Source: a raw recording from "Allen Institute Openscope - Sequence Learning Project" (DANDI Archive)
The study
Head-fixed mice on a running wheel passively watch three 2 s natural movie clips (A, B, C) while two-photon microscopy images four visual cortical areas at two depths each. Random-order sessions come before and after training on the fixed sequence A-B-C. The study asks whether cortical neurons come to predict a learned sequence, and whether this is common to several areas.

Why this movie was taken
One of many recordings, not chosen for what it shows. Awake female mouse 688426 (153 days, Cux2-CreERT2;Camk2a-tTA;Ai93), random-order session after three training sessions, 4 min in. Lateromedial visual cortex (LM), 267 µm deep. GCaMP6f in upper-layer excitatory neurons brightens when a cell fires. Left: fluorescence. Right: same field as dF/F against each pixel's median in the clip, 0% black to +57% white; flickering speckle is noise. 142 frames over 59.32 s (about 0.42 s each, 4 raw frames averaged), so brief events are blurred; 1.15 µm per pixel, single plane, smoothed, motion-corrected by the authors. Onsets (s): grey -1.2, C 0.8, B 2.8, B 4.8, grey 6.8, A 8.8, A 10.8, grey 12.8, B 14.8, grey 16.8, then a new stimulus about every 2 s. Wheel speed averages 0 until 15 s, then 0-18 cm/s per 3 s bin.

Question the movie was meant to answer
Which cells, if any, change fluorescence, when, and does this relate to the clips, grey screen or running?

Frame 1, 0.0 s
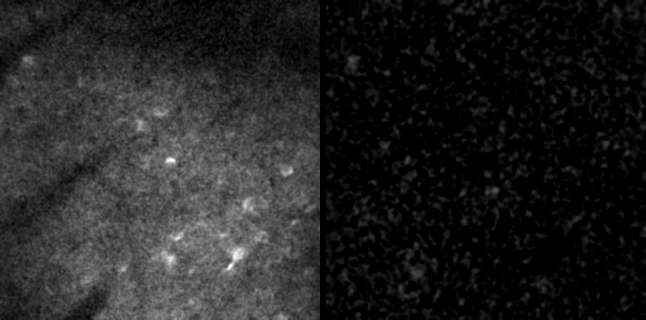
This is a population of upper-layer excitatory neurons in LM, a higher visual area that receives strong input from V1. When one of these pyramidal cells fires, calcium enters through voltage-gated channels and binds GCaMP6f, which brightens within tens to hundreds of milliseconds and fades over roughly a second. In other recordings, such cells fire sparsely, each driven by particular visual features and scaled by arousal and locomotion. The experiment probes whether the clips, grey screen or running recruit particular cells. After three training sessions, random order also breaks the learned A-B-C sequence, so responses could carry expectation as well as image content.

At this moment the mouse is stationary, about 1.2 s into grey, and the network looks quiet. About a dozen somata or processes stand out from diffuse neuropil, but most sit near their own median in dF/F, so their brightness probably reflects high expression or resting calcium rather than firing. A cell near the upper-left edge is slightly raised, possibly the tail of an earlier event, though it barely exceeds the noise. The dark oblique bands are probably blood vessels, which contain no indicator and shadow the tissue beneath. Clip C, 0.8 s from now, gives the first test of visual drive.

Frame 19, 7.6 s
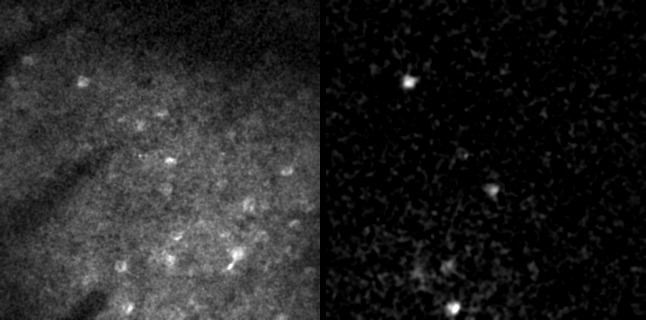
LM answered the switch from grey to clip C with a few strongly firing neurons and a brief, faint rise in neuropil, strongest around them, probably from axons and dendrites driven together. At 1.3 s, half a second into C, a cell at the left edge had more than doubled its fluorescence, and it was back near baseline by 2.5 s. A neuron beside the lower-left vessel was already rising then, but peaked at 2.1 s, 1.3 s into C, and faded through both B clips until about 6 s. That outlasts GCaMP6f's usual decay, so it probably kept firing at a falling rate. Two thin processes above it, probably dendrites, flared at 1.7 s and were gone by 2.5 s, since thin neurites clear calcium faster.

Two cells on the right rose near the B-to-B boundary, with a weak, field-wide neuropil rise at 4.6 s, but activity was almost gone late in the second B. An upper-left neuron then lit up at the switch to grey, between 6.7 and 7.2 s, together with a bottom-edge cell. Now, 0.8 s into grey, the upper-left cell is already fading, the bottom-edge cell is still bright, and a central cell is weakly raised. The stationary wheel rules out running. Clip offset or the luminance change could drive them, but spontaneous firing remains possible until grey repeats.

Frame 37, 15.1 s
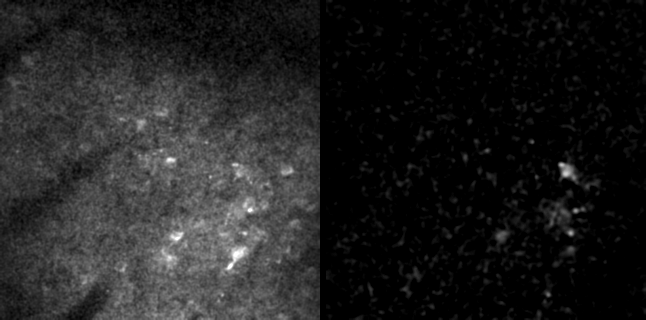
LM keeps passing activity among a few neurons, with little sign of a reliable grey response. The upper-left, bottom-edge and central cells active 0.8 s into the earlier grey had faded by its end, as a brief group of upper-right cells and neuropil rose at 8.8-9.3 s. None of the three was raised in the next grey, when a right-hand neuron fired strongly instead. This weakens clip offset or luminance as their driver and favours spontaneous firing. The right-hand neuron, probably one of the two weakly raised near 5 s, peaked 0.7 s into this grey.

The clearest repeat came in the first A. At 9.7 s, 0.9 s after A began, the neuron beside the lower-left vessel and the same two thin processes lit up almost exactly as they had 0.9 s into C. Both were the first clip after grey, with the mouse still, so contrast onset or a feature shared by the clips could recruit this group. The soma then decayed through the second A, which brought no new burst, as adaptation to the repeat would predict, though two cases may be coincidence. Its neighbour, weakly raised in the first grey, brightened late in the second A.

Now, 0.3 s into B, the right-hand neuron, nearly dark at 14.7 s, is modestly raised again, with a second soma and nearby points and neuropil. B or arousal may contribute, but running may be starting, so slight tissue displacement could mimic this patchy rise.

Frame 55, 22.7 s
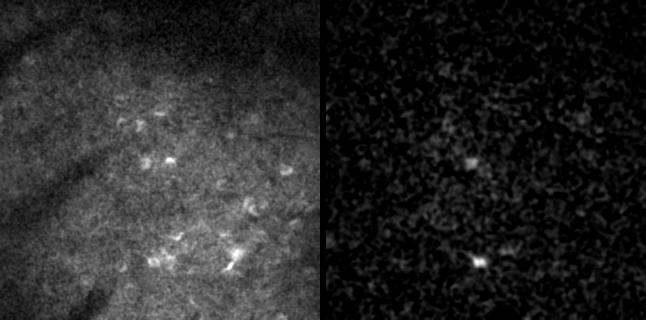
LM still fires through small, changing sets of neurons, beginning with two somata and a set of fine neurites around the start of running. One lower soma, weakly raised at 15.1 s, saturated with calcium at 15.6 s, 0.8 s into B, with a process visible, and faded by 16.4 s. The diffuse patch beside it became a bright soma by 16.4 s, peaked 0.4-0.7 s into grey and faded by 18.9 s, which makes real firing more likely than the tissue displacement I raised earlier. Long branching processes near it and toward the lower right, probably dendrites or local axons, lit up from 16.8 to 17.5 s. B may have started this, but the grey-screen peak and the onset of running leave the driver open.

Other neurons took over. A central one rose as grey began, with a beaded process beside it. Then two neighbouring upper-left neurons fired in turn, the lower one in the frame when B began at 18.9 s and the upper one saturating at 19.4 s, so B could have driven them. By 20.2 s different cells were active, and at 21.5 s, 0.6 s into a second B, LM was nearly silent. Now two more neurons are bright as C begins.

The neuropil looks slightly raised from 17.7 s, mostly within the noise. Running or arousal could contribute, but no cell has stayed elevated as a sustained running signal would predict.

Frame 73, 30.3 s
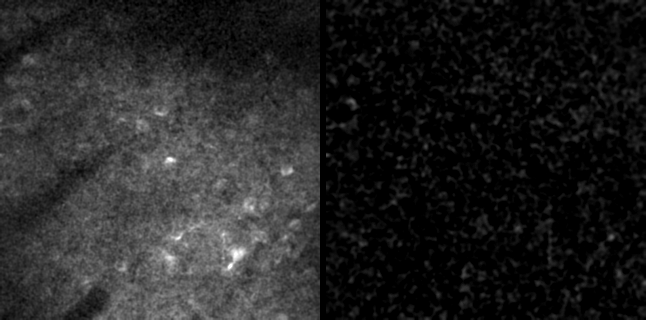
LM concentrated its firing in one central neuron, then fell almost silent. That cell was weakly raised at 22.7 s, in the frame that spans the onset of C at 22.9 s, and saturated the display by 23.1 s, with several dendrites filled by calcium. A lower neuron and a right-hand one were bright with it. It had dimmed by 24.8 s, then brightened again at 25.2 s, just after B began, and at 26.1 s, before fading by 27.8 s. Separate bursts probably reloaded its calcium. The first burst fits C onset and the second B onset, but the third came mid-clip.

A neighbour, probably the central cell of the earlier grey, rose only around 25.2 s, so adjacent cells do not share the same timing. An upper-right neuron at 26.5 s and a right-hand one at 27.8 s were weaker. The slightly raised neuropil subsided after 24.0 s, even though the wheel averaged its fastest so far from 24 to 27 s, so running did not sustain it.

At 29.0 s and now LM is nearly quiet, although C has been back on since 28.9 s and the mouse is still running. None of the cells bright at the earlier C onset has responded, which weakens C as their driver. The faint rim with a dark centre at the left edge is probably a soma with an indicator-poor nucleus, weakly active or brought slightly into focus.

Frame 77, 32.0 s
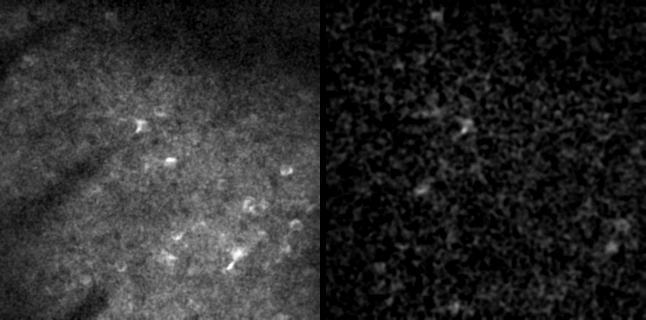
LM moved from near silence to several weakly active neurons, about 1.1 s into clip B, which began at 30.9 s. A cell at the upper edge was already raised at 30.7 s, so B probably did not start its firing; it had dimmed by 31.6 s and remains faintly raised. An upper-central neuron then brightened, clearly so by 32.0 s, with nearby processes, together with a soma beside the oblique vessel, two lower-right cells (one already faint at 31.6 s) and slightly higher neuropil.

Shared visual drive reaching LM within the clip could recruit these scattered cells together, but so could arousal. The mouse is running at about the pace of the preceding silent seconds, so running alone is a poor explanation. The left-edge rim persisted until 31.1 s and was gone by 31.6 s. The vessels and the steady bright somata kept their outlines throughout, so a large focal shift is unlikely and weak firing in that cell is possible.

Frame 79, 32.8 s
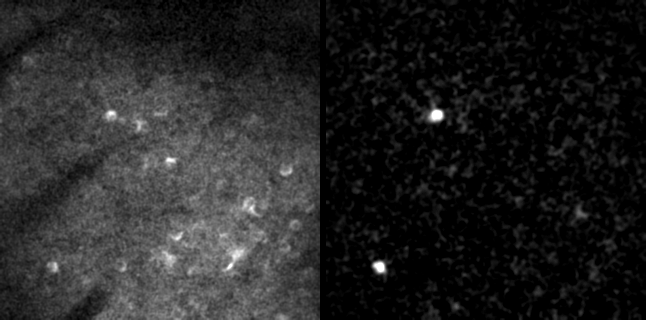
LM shifted from weak activity scattered over several cells to strong firing in just two neurons. A soma left of the lower-left vessel, barely raised at 32.0 s, was intensely bright by 32.4 s and has stayed so; an upper-left neuron was modestly raised at 32.4 s and saturates the display scale now. The successive rises, each within about one frame, fit separate bursts of spikes loading calcium into each cell. Staying bright suggests the first cell fired repeatedly or strongly.

Both rises began before the change due near 32.8 s, so the next stimulus cannot have started them. They fell about 1.2-1.6 s into the current stimulus, so late clip features could have driven them, but spontaneous firing fits too.

Meanwhile the upper-central neuron and the cell beside the oblique vessel faded, and the neuropil fell back. That argues against a sustained, population-wide arousal or running effect, and two isolated, compact somata are hard to explain by focal shift.

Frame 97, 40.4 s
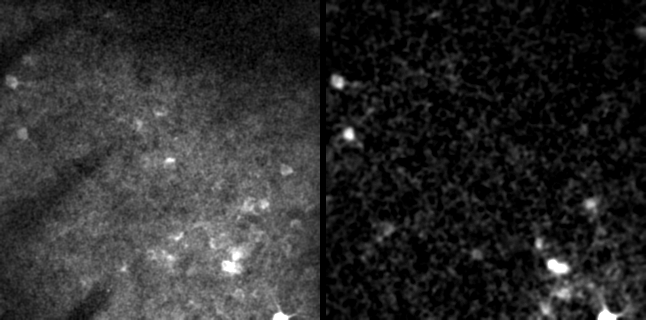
LM moved from isolated, recurring bursts to the strongest coactivation so far. After the upper-left neuron faded by 34.1 s, the soma left of the lower-left vessel dimmed, then peaked again at 35.3, 37.0 and 38.3 s and was lost by 40.4 s. Its falls between peaks suggest repeated bursts reloading calcium. The first two of these began around the onsets of two successive C clips (34.9 and 36.9 s), but the last rose halfway through the second C and the 32.4 s burst came late in B, which favours spontaneous or state-dependent firing. Other cells flickered alongside: a neighbour at 35.3 s, an upper-right cell at 35.8-36.3 s, left-edge cells at 37.0 s, and an upper cell with the upper left-edge soma at 38.3-38.7 s.

Now, 1.5 s into clip B, a bottom-edge neuron saturates with calcium, making its dendrites visible. A lower-right pair, a right-hand cell, the upper left-edge soma, another soma below it and nearby neuropil are also raised. The right-hand region was faintly up at 39.1 s, so recruitment was slightly staggered. Shared visual drive, recurrent excitation or arousal could explain this. The mouse had been running at a similar or higher speed for seconds beforehand without such a group event, so running alone is not enough.

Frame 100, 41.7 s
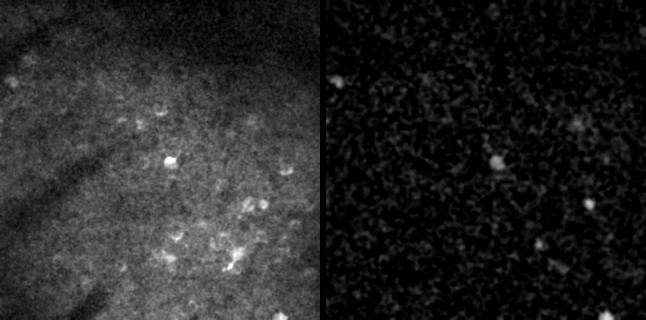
LM's coactivation broke up cell by cell as clip B gave way to grey at 40.9 s. The bottom-edge neuron lost its visible dendrites by 40.8 s and dimmed progressively to a modest somatic signal, as expected when firing slows and calcium is cleared. The surrounding neuropil fell back too, so any shared drive from the clip, recurrence or arousal was brief.

Other cells followed different courses. The upper left-edge soma stayed bright to 40.8 s while its lower neighbour nearly vanished. A small cell beside the lower-right pair, up since 40.4 s, held until 41.2 s. The right-hand cell dipped and then recovered, and the central, constantly bright neuron is weakly raised now, 0.8 s into grey. Removal of the clip did not silence every cell at once, so firing outlasted the image in some of them.

The pair stayed bright to 41.2 s, then almost disappeared in one frame. The tapered process of the constantly bright soma above became visible again once the pair's signal was gone. That soma otherwise looks as it did before the event, so the loss probably reflects firing that stopped and calcium that cleared, though a small focal change could sharpen it.

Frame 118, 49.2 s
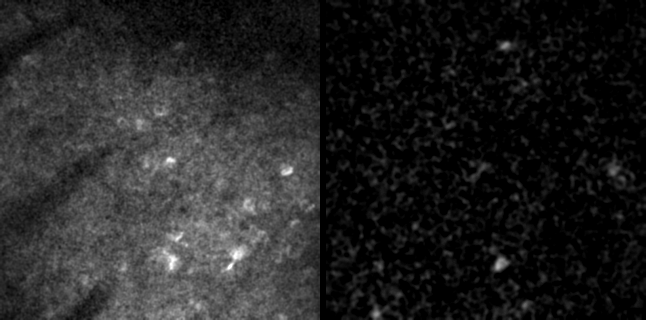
LM fell back to near silence through 4 s of grey, then resumed sparse firing as clips returned. The central, right-hand and bottom-edge cells and the upper left-edge soma were back near baseline by 42.5 s, as expected if firing stopped and calcium was cleared. The wheel was also still from 42 to 45 s, so lack of drive and low arousal could both explain the quiet. The central soma looks bright at baseline, so its resting brightness does not indicate firing.

The upper left-edge soma broke the silence alone at 44.6 s, still in grey, and fired again at 45.9 s, 1 s into B. The left-edge cell that flared in the opening C was weakly raised at 46.3-46.7 s, and the repeatedly bursting cell left of the lower-left vessel fired at 48.0 s and was gone by 48.8 s. An upper cell and a lower-central soma then lit up at 48.4 s, late in A.

Now, 0.3 s into a second A, that upper cell is fading, the lower-central soma has brightened again, and a right-hand cell is weakly raised. The upper cell's firing began in the previous clip, so onset drive could account for only the other two.

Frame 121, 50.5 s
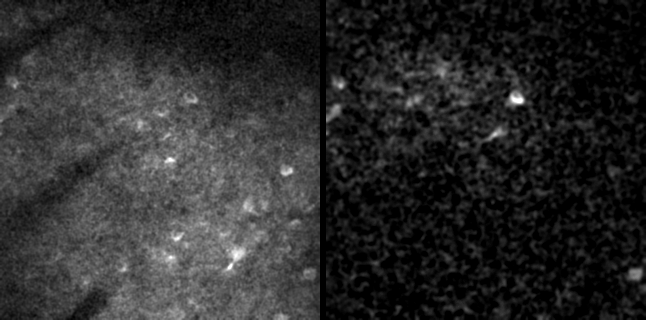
LM went quiet, then recruited a new, mostly upper-left group within about one frame. The upper cell from 49.2 s was gone by 49.6 s and the lower-central soma nearly so, which fits small, quickly cleared calcium transients. The right-hand cell was slightly stronger at 49.6 s, then faded.

After near silence at 50.1 s, an upper-central neuron is now intensely bright, its calcium signal forming a rim around an indicator-poor nucleus, as expected of a real soma. A tapered structure below it, two left-edge somata and a lower-right-edge cell are also raised. Upper-left neuropil has risen about 7%, roughly three times the rise in the lower field, suggesting locally shared axonal and dendritic activity rather than a uniform arousal effect.

This comes 1.6 s into the second A, before B begins at 50.9 s, so late clip content, recurrent activity or running could drive it. The vessels and constantly bright somata keep their outlines, so axial movement is unlikely to have produced the rise.

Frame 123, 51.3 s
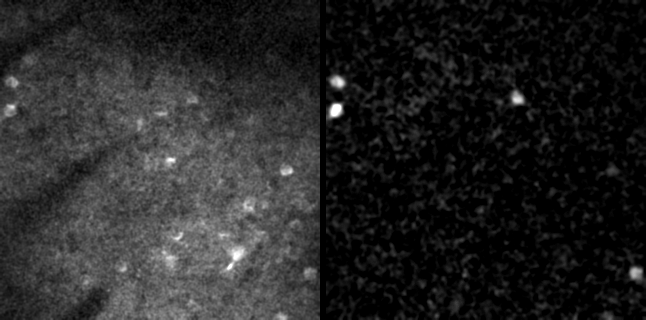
LM's brief upper-left coactivation narrowed to four somata as A gave way to B at 50.9 s. The two left-edge neurons, only modestly raised at 50.5 s, brightened strongly by 50.9 s and remain bright, the lower one saturating the display scale. Continued spiking probably kept loading their calcium. Their rise began before the change, so B could at most have prolonged it. The upper one is the same soma that was bright at 40.4 s and that fired alone at 44.6 and 45.9 s, but its partner then lay about 30 µm below the present one. It therefore joins different neighbours on different occasions, which gives little support for a fixed, co-driven pair.

The upper-central neuron stayed intense until 50.9 s and is now dimming, as expected when firing slows. The tapered structure vanished by 51.3 s and the upper-left neuropil fell back, consistent with brief shared input and faster calcium clearance in thin processes. The lower-right-edge cell stays raised, while most of LM remains quiet, with no broad onset response to B.

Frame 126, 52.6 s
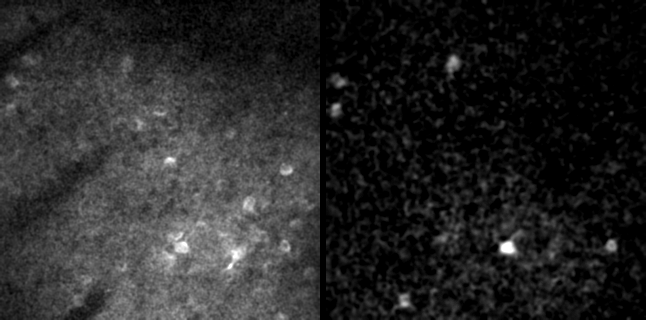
LM's left-edge and upper-central activity decayed cell by cell, then a different, mainly lower group began firing within about one frame. The upper left-edge neuron had dropped close to baseline by 52.2 s while its lower neighbour stayed bright, so any shared input did not keep them firing equally long. The upper-central and lower-right-edge cells faded gradually, as expected during calcium clearance, and a right-hand cell was raised only at 51.7 s.

Now a lower-central neuron saturates the display scale with a short process, probably a dendrite, beside it. Weaker somata are raised at the lower right, lower left and upper left, and the upper left-edge cell has partly recovered. Lower-field neuropil rose too, reversing the upper-left bias of 50.5 s, which suggests locally clustered input.

This is 1.7 s into B, before the next B at 52.9 s. Like 40.4 and 50.5 s, it came late in a clip, but largely different cells took part. The wheel is still during these seconds, so running does not explain it. Late clip content, anticipation, spontaneous recurrent activity or coincidence could.

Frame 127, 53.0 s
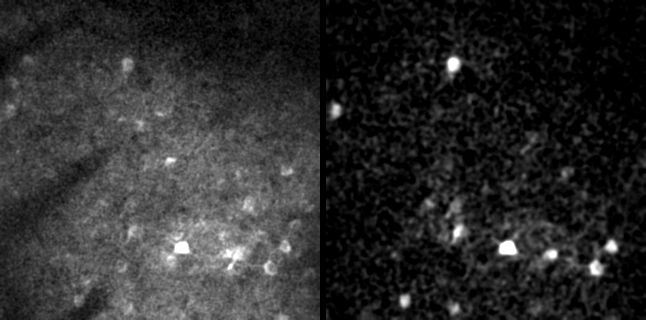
LM's late-stimulus firing grew into the widest coactivation so far, spanning the change from B to B at 52.9 s. The lower-central neuron brightened further, and calcium signal now extends into two thin processes, probably dendrites. The upper-left neuron went from modest to saturating, and the lower-right and lower-left somata also strengthened. All four were already raised at 52.6 s, so the new stimulus did not start their firing, though it could have boosted it.

At least three somata joined within this frame: one left of the lower-central cell, one to its right and one at the lower right with an indicator-poor nucleus. The frame averages roughly the first half second of the new B, so onset drive could have recruited them; spreading recurrent activity or shared late-clip drive fit too. Running does not, because the wheel stands still over these seconds. The neuropil rose about 3% across the field and 5% around the lower-right cells, so input or recurrent activity was widespread while only about ten somata fired strongly.

The upper left-edge cell's recovery collapsed while its lower neighbour stayed bright. The constantly bright somata kept their outlines, which makes focal shift a poor explanation for such a broad set of gains.

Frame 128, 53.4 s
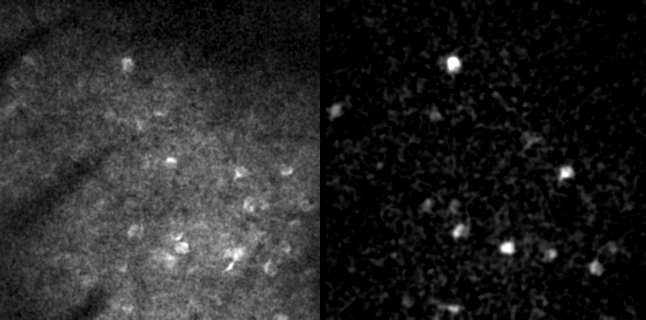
LM's wide coactivation is breaking up about 0.5 s into the new B, with most cells losing calcium while one newly fires. The lower-central neuron has shrunk from a saturated soma with visible dendrites to a dimmer soma, and the dendritic signal is gone. That fits slowed firing, with calcium cleared faster from thin processes. The lower-right somata have dimmed, one almost to baseline, and the lower-left soma is lost. The upper-left neuron still saturates, and the soma left of the lower-central cell has dimmed only slightly, so their firing probably continued longer.

The right-hand cell, barely raised at 53.0 s, is now bright. Unlike the others, its timing suits onset drive, but the same cell fired in grey at 13.5 s and near C onset at 23.1 s, so spontaneous firing remains likely. With only one clear addition and the neuropil already falling, a broad onset response is not supported, and the still wheel rules out running.

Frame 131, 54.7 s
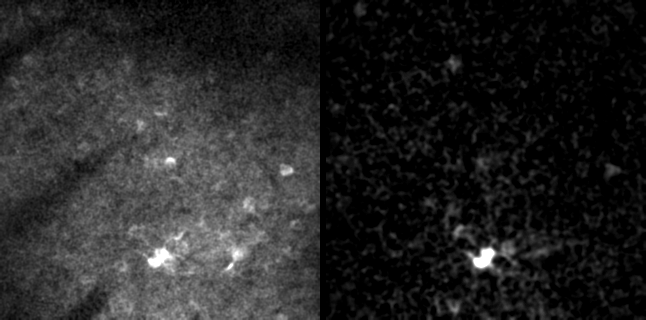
LM finished clearing calcium from the wide coactivation, then one lower-central site fired intensely. The right-hand cell faded within one frame and was gone by 54.3 s, so any onset response was brief. The lower-central neuron, its left neighbour and the upper-left neuron dimmed more gradually and are still faintly visible, as expected of indicator decay after firing slows.

Between those two lower somata, a patch barely above noise at 54.3 s now saturates the display scale, with short processes, probably dendrites, radiating from it. Such a steep rise, to nearly twice its resting fluorescence or more, suggests a dense burst of spikes. Its outline has two lobes, and the lower-left one sits where a neuron fired without the other at 22.7-23.1 s, so these are probably two touching neurons firing together. A large rise in raw fluorescence makes focal shift alone unlikely.

It comes about 1.8 s into B, in the frame around the switch to grey at 54.9 s, so clip offset had little time to start it. This is another late-stimulus event with the mouse still, but nearly confined to one site, which weakens a population-wide late-clip or anticipatory signal.

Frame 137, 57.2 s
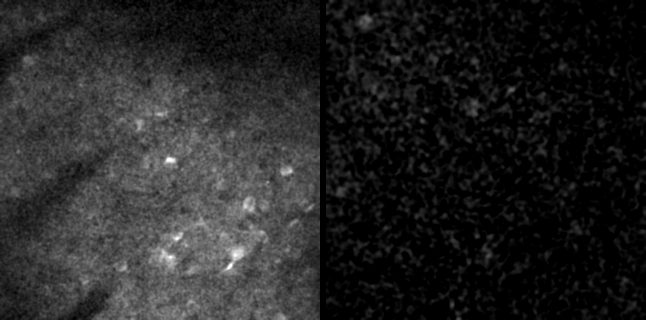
LM has returned to near silence as the intense lower-central site cleared its calcium over about 2 s. Its two lobes separated in time: the lower-left one had halved by 55.5 s and was almost gone by 56.0 s, while its partner still saturated the display, then shrank and dimmed until lost now. Unequal decay supports two touching neurons. The partner stayed at the display ceiling for over a second, so it probably kept firing after its neighbour stopped, unless its peak was simply far higher. The fine processes and nearby diffuse signal disappeared sooner.

The switch to grey at 54.9 s recruited no visible group; the right-hand cell rose slightly at 55.1 s but was already raised beforehand, and was gone by 55.5 s. Now, 0.3 s into B, an upper-left soma, an upper-central patch and upper-left neuropil are faintly raised. B onset, or arousal as the mouse starts running again around this time, could contribute, but the signals barely exceed noise.

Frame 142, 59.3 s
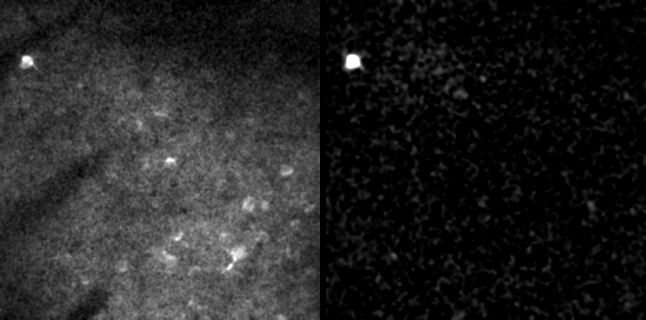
LM ended the clip by concentrating its firing in one neuron near the upper-left edge, after a brief scatter elsewhere. The different upper-left soma faintly raised at 57.2 s strengthened at 57.6 s and faded. An upper-central soma and two on the right then rose at 58.1 s with nearby neuropil, and largely faded within a frame, as small transients would.

The edge neuron was modestly raised at 58.5 s and more than doubled its fluorescence by 58.9 s, with a short process, probably a dendrite. It still saturates now, so a strong burst probably loaded its calcium. Its rise began late in B, before C started at 58.9 s, so C could only have boosted it. A small right-hand cell, the one active at 40.4-41.7 s, flared in the frame as C began and is almost gone; onset drive is possible.

The mouse is running again, yet no broad rise accompanies it. Over this minute, sparse, shifting bursts dominate, and the widest one came with the wheel still. No cell follows clips, grey or running throughout; the closest case is the lower-left soma that fired 0.9 s into both C and A early on. With few repeats, weak tuning remains possible.

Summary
Upper-layer excitatory neurons in LM turn visual input, recurrent input and arousal into spikes; calcium entering with those spikes brightens GCaMP6f, then clears over about a second. Here LM fired through small, changing sets of cells separated by near silence (27.3-30.3, 42.5-44.2 and 50.1 s). While the mouse was stationary, one cell flared 0.5 s into C (1.3 s). A lower-left soma fired with two thin processes 0.9 s into C and again 0.9 s into A (1.7 and 9.7 s). As running began, one soma flared at 15.6 s, another rose in B and peaked in grey, and fine neurites lit up (16.8-17.5 s). A central neuron fired in separate bursts at 23.1, 25.2 and 26.1 s, and one left of the lower-left vessel burst repeatedly between 32.4 and 38.3 s. Wider coactivations came at 40.4, 50.5 and 52.6-53.0 s; the last involved about ten cells and a field-wide neuropil rise, then broke up from 53.4 s. Two touching lower-central neurons fired at 54.7 s and cleared over about 2 s. An upper-left-edge neuron saturated the display at 58.9-59.3 s. Fine dendrites usually lost signal before somata.

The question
The movie answers this partly. It shows clearly that individual cells change and when: compare near silence at 30.3 s with 53.0 and 59.3 s. Running does not explain the pattern: the widest event came with the wheel still (51-54 s), LM was almost silent at 8 cm/s (27-30 s), and the number of active sites per 3 s was unrelated to speed. Clips held slightly more active sites per frame than grey (1.7-2.1 against 1.4), but that difference is no larger than shuffling the stimuli gives. The quietest grey (42.9 s) also had a still wheel, so the two cannot be separated there. Cells bright early in one grey (7.6 s) were not raised in the next (13.9 s). The strong burst at the onset of C (23.1 s) did not recur when C returned at 28.9 s. Some bursts began before a stimulus change (32.4, 52.6, 58.5 s), ruling out the next clip as their trigger. The lower-left repeat in C and A is the best candidate for a visual response. One minute with five or six showings of A and C is too short for a firm test. Vessels and constantly bright somata kept their outlines, so large focal shifts are unlikely, though small ones could alter weak signals.

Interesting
1. The lower-left soma and the same two processes repeated their pattern 0.9 s into the first clip after grey, once for C and once for A, but not at the five later grey-to-clip switches. Contrast onset gated by quiet wakefulness, a shared image feature or coincidence could explain this; confidence is low to moderate. Averaging all grey-to-clip switches in the session, split by running, would test it.

2. The clearest coactivations began 1.5-1.7 s into a clip (B at 40.4 s, A at 50.5 s, B at 52.6 s), with largely different cells. Late clip content, anticipation or spontaneous recurrent events could do this; confidence is low, because across the minute late phases held no more activity than early ones. Aligning all trials to clip identity and position, and comparing sessions before and after training, would test it.

3. The upper left-edge soma fired with one neighbour at 40.4 s, alone at 44.6 and 45.9 s, and with a different neighbour at 50.5-51.3 s. This argues against a fixed pair with common drive and suggests flexible recruitment; confidence is moderate. Neuropil-corrected correlations across the session would test it.

4. The central and lower-right bright somata kept high resting fluorescence, mostly without large dF/F events. High expression, raised resting calcium or poor cell health could explain this; the brightness is clear, the cause unknown. A calcium-independent red reference or lifetime imaging, plus checks for nuclear filling, would help separate these.

